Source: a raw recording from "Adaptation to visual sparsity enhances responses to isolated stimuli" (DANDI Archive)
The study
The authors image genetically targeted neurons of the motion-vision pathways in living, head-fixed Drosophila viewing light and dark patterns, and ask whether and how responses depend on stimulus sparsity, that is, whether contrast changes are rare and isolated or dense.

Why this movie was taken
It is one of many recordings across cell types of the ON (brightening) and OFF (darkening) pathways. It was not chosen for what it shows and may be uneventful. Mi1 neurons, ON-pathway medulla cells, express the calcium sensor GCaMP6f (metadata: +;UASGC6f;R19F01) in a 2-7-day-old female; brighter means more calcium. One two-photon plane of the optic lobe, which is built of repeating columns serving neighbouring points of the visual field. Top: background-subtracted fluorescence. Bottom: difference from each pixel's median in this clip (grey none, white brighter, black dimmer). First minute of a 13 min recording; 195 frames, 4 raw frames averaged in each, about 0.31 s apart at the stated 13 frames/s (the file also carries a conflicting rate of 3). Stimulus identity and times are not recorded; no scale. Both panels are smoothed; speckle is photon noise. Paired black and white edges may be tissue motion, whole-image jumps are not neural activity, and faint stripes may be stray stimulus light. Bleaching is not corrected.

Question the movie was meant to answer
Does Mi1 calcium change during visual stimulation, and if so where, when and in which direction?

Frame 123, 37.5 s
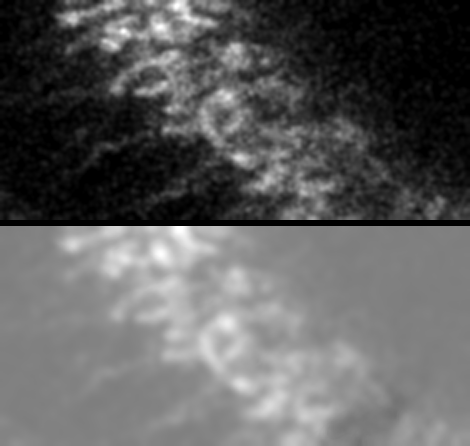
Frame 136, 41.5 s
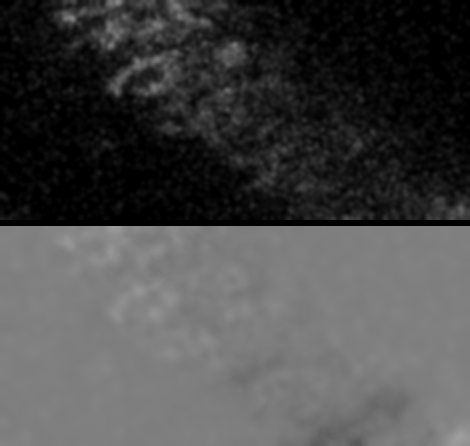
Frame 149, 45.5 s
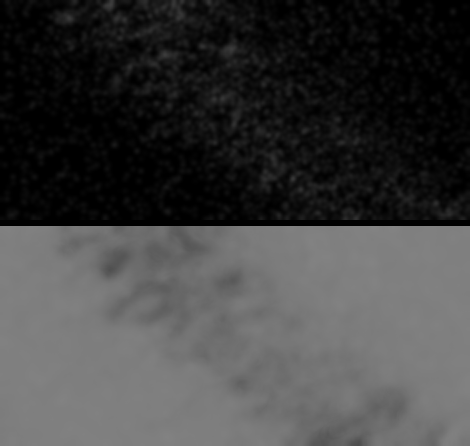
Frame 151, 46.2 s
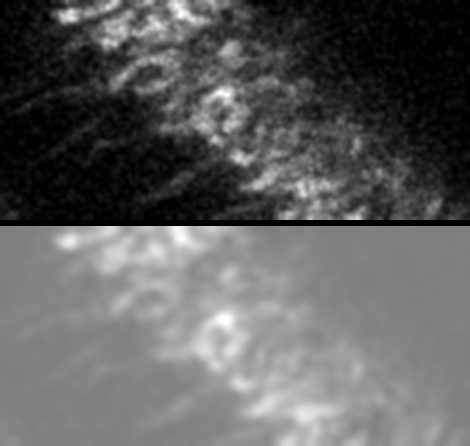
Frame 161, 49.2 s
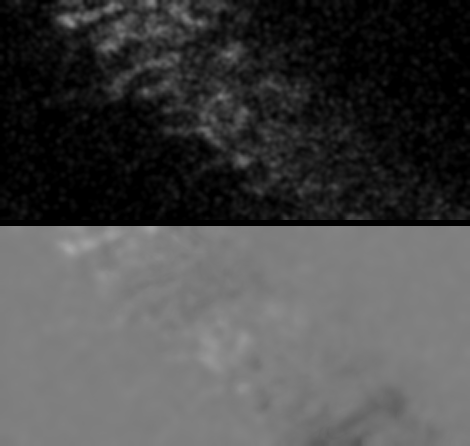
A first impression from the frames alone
Outlying neurites are most prominent near episode onset and lose contrast while arbors remain bright. Frames: several neurites are already distinct at 45.8 s while arbors are only modestly raised and the far-end ring is near its median. They are strong at 46.2 s but faint at 47.7 s, when arbors are at least as bright. They are strong at 37.2 and 53.8 s and weaker by 56.0 s; the earlier episode is similar, strong at 25.5 s and faint by 28.9 s. At 39.1 s they are still visible, so the fading is not uniform. Inference: these fibres may have faster or more transient calcium than arbors, because thin processes have a high surface-to-volume ratio or because voltage-gated entry inactivates, so they could report the onset of depolarisation. A small focus shift at onset, perhaps with fly movement, is the main alternative. The summary treats the fibres as following the arbors; a lead or early decay would be new.

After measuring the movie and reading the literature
Thin Mi1 fibres run slightly ahead of arbors
In one fly, thin fibres of Mi1 visual neurons dimmed about 0.2 seconds before the branched arbors in all 11 responses, but most of that gap can come from how brightness scales with calcium, leaving a lead of under a tenth of a second with no known cause.

Two tests that this claim needs could not be run: a structural marker for focus, and the 13 Hz data. A third was run and partly went against it. A static brightness curve, in which fibre signal rises slightly faster than in proportion to arbor signal, yields a half-decay lag of 0.60 frame and scores 11 of 11 in 44% of simulations. The visible early fading is therefore largely ordinary.

What is seen: in one Mi1 fly, fibres reach half-decay before arbors in 11 of 11 episodes, by 0.72 frame or about 0.22 s. They do not rise earlier (6 of 11). The frame quoted at 47.7 s lies in the fall, so the reader's 'arbors remain bright' does not hold there. Fibres recover at a second peak within one episode, which disfavours simple inactivation.

What survives: the static curve predicts fibres rising about 0.3 frame late, and they do not. After fitting it, fibres remain higher while rising than while falling in 11 of 11 episodes (sign-flip p<0.001). The derivative term, 0.088 s (0.057-0.125), is reached in 0 of 500 static simulations. Locally matched fibres are positive in 7 of 7, five beyond 2 SE. This is a lead of under a tenth of a second on both edges.

What speaks against it: powers of 1.8 or more remove the half-decay lag (7 of 11, then 3 of 11), and dim tissue across the band, powered 1.3, matches fibre half-decay (6 of 11 and 5 of 11). Dim margins carry a smaller lead too (0.037-0.043 s). The second Mi1 fly gives 5 of 6 locally, but its pooled value fits a static curve (P=0.15) and only 1 of 3 episodes agrees. Tm1 fibres go the other way on the left (2 of 6) and show nothing on the right (5 of 14).

Could processing create it? Averaging four frames blurs a sub-frame lag but acts equally on both structures; binning again keeps the sign (0.14-0.15 s). Scan order is excluded as a simple gradient. Registration does not remove it. The one-minute excerpt limits it to 11 episodes. Flank subtraction is not the cause, since unsubtracted fibres agree.

Mechanism is untested. PMC2034355 already shows faster calcium in thinner compartments; what might be new is only a small Mi1 fibre lead in one fly. The source paper was not available.

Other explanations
1. Static nonlinearity alone. For: reproduces the half-decay lag and often 11/11. Against: predicts later fibre onset, not seen; rise/fall residual 11/11; 0/500 simulations reach the derivative term. As the sole cause: 0.2.
2. Indicator off-kinetics that depend on occupancy, or a property of all dim structures. For: dim margins 0.037-0.043 s; powered dim tissue matches fibre half-decay. Against: fibres still lead dim tissue by a 0.067 s derivative term; no brightness-lag link among arbor patches (rho 0.03), but those are all fairly bright. 0.3.
3. Focus or movement. For: shifts of 4-6 px in some falls; rise-fall pattern correlation 0.92-0.93 is slightly below split-half 0.94-0.97. Against: survives registration; sharpness changes 4%, fibre ratio 30%. Early dimming of the flanks is weak evidence, because they contain blur from the fibres. 0.1.
4. Columns responding at different times. For: activity travels; this reversed the pooled Tm1 result; some matches are poor (r 0.83). Against: locally matched fibres 7/7. 0.15.
5. Scan order across the frame. Against: position extrapolates to 0.002 s at the fibres (95% -0.030 to 0.035). Below 0.05.
6. True raw onset lead: 6/11, not supported.

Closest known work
Nearest opened: PMC2034355 (passages): fluorescence rises and decays about twice as fast in neocortical spines as in parent dendrites, attributed to surface-to-volume ratio plus lower buffering. Same: a smaller compartment is faster on rise and fall. Differs: pyramidal neurons in slices, single spikes, synthetic dye, spines.
PMC13211874 (passages): GCaMP6f in C2/C3 by layer and cell body, kinetics similar; no Mi1 fibre-arbor comparison found.
PMC6079023 (passages): Mi1 layers 8-10; indicator affinity alters timing; supports the indicator rival.
PMC5138832 (passages): slow high-affinity GCaMP kinetics distort transients.
PMC6845231 (passages): ON pathway; cites Yang et al. 2016 (Cell, subcellular voltage and calcium imaging), the likeliest precedent, which was not found and not read.
Left as possibly new: only a sub-frame fibre lead in Mi1, in one fly.

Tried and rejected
Plain half-decay as proof of kinetics: rejected, because a static power reproduces it. Raw onset lead: rejected. Scan-order offset: rejected. Pooled Tm1 early decay 9/11: locally matched fibres do not show it. Single-neuron event, frames 10-14: too displaced and noisy to decide. Frame-wise permutation is optimistic and is replaced by the episode sign-flip. A calcium-independent marker and the 13 Hz data could not be tested. The patch null used a 16 px grid and added noise, while the fibre match used an 8 px grid, so it is not identical.

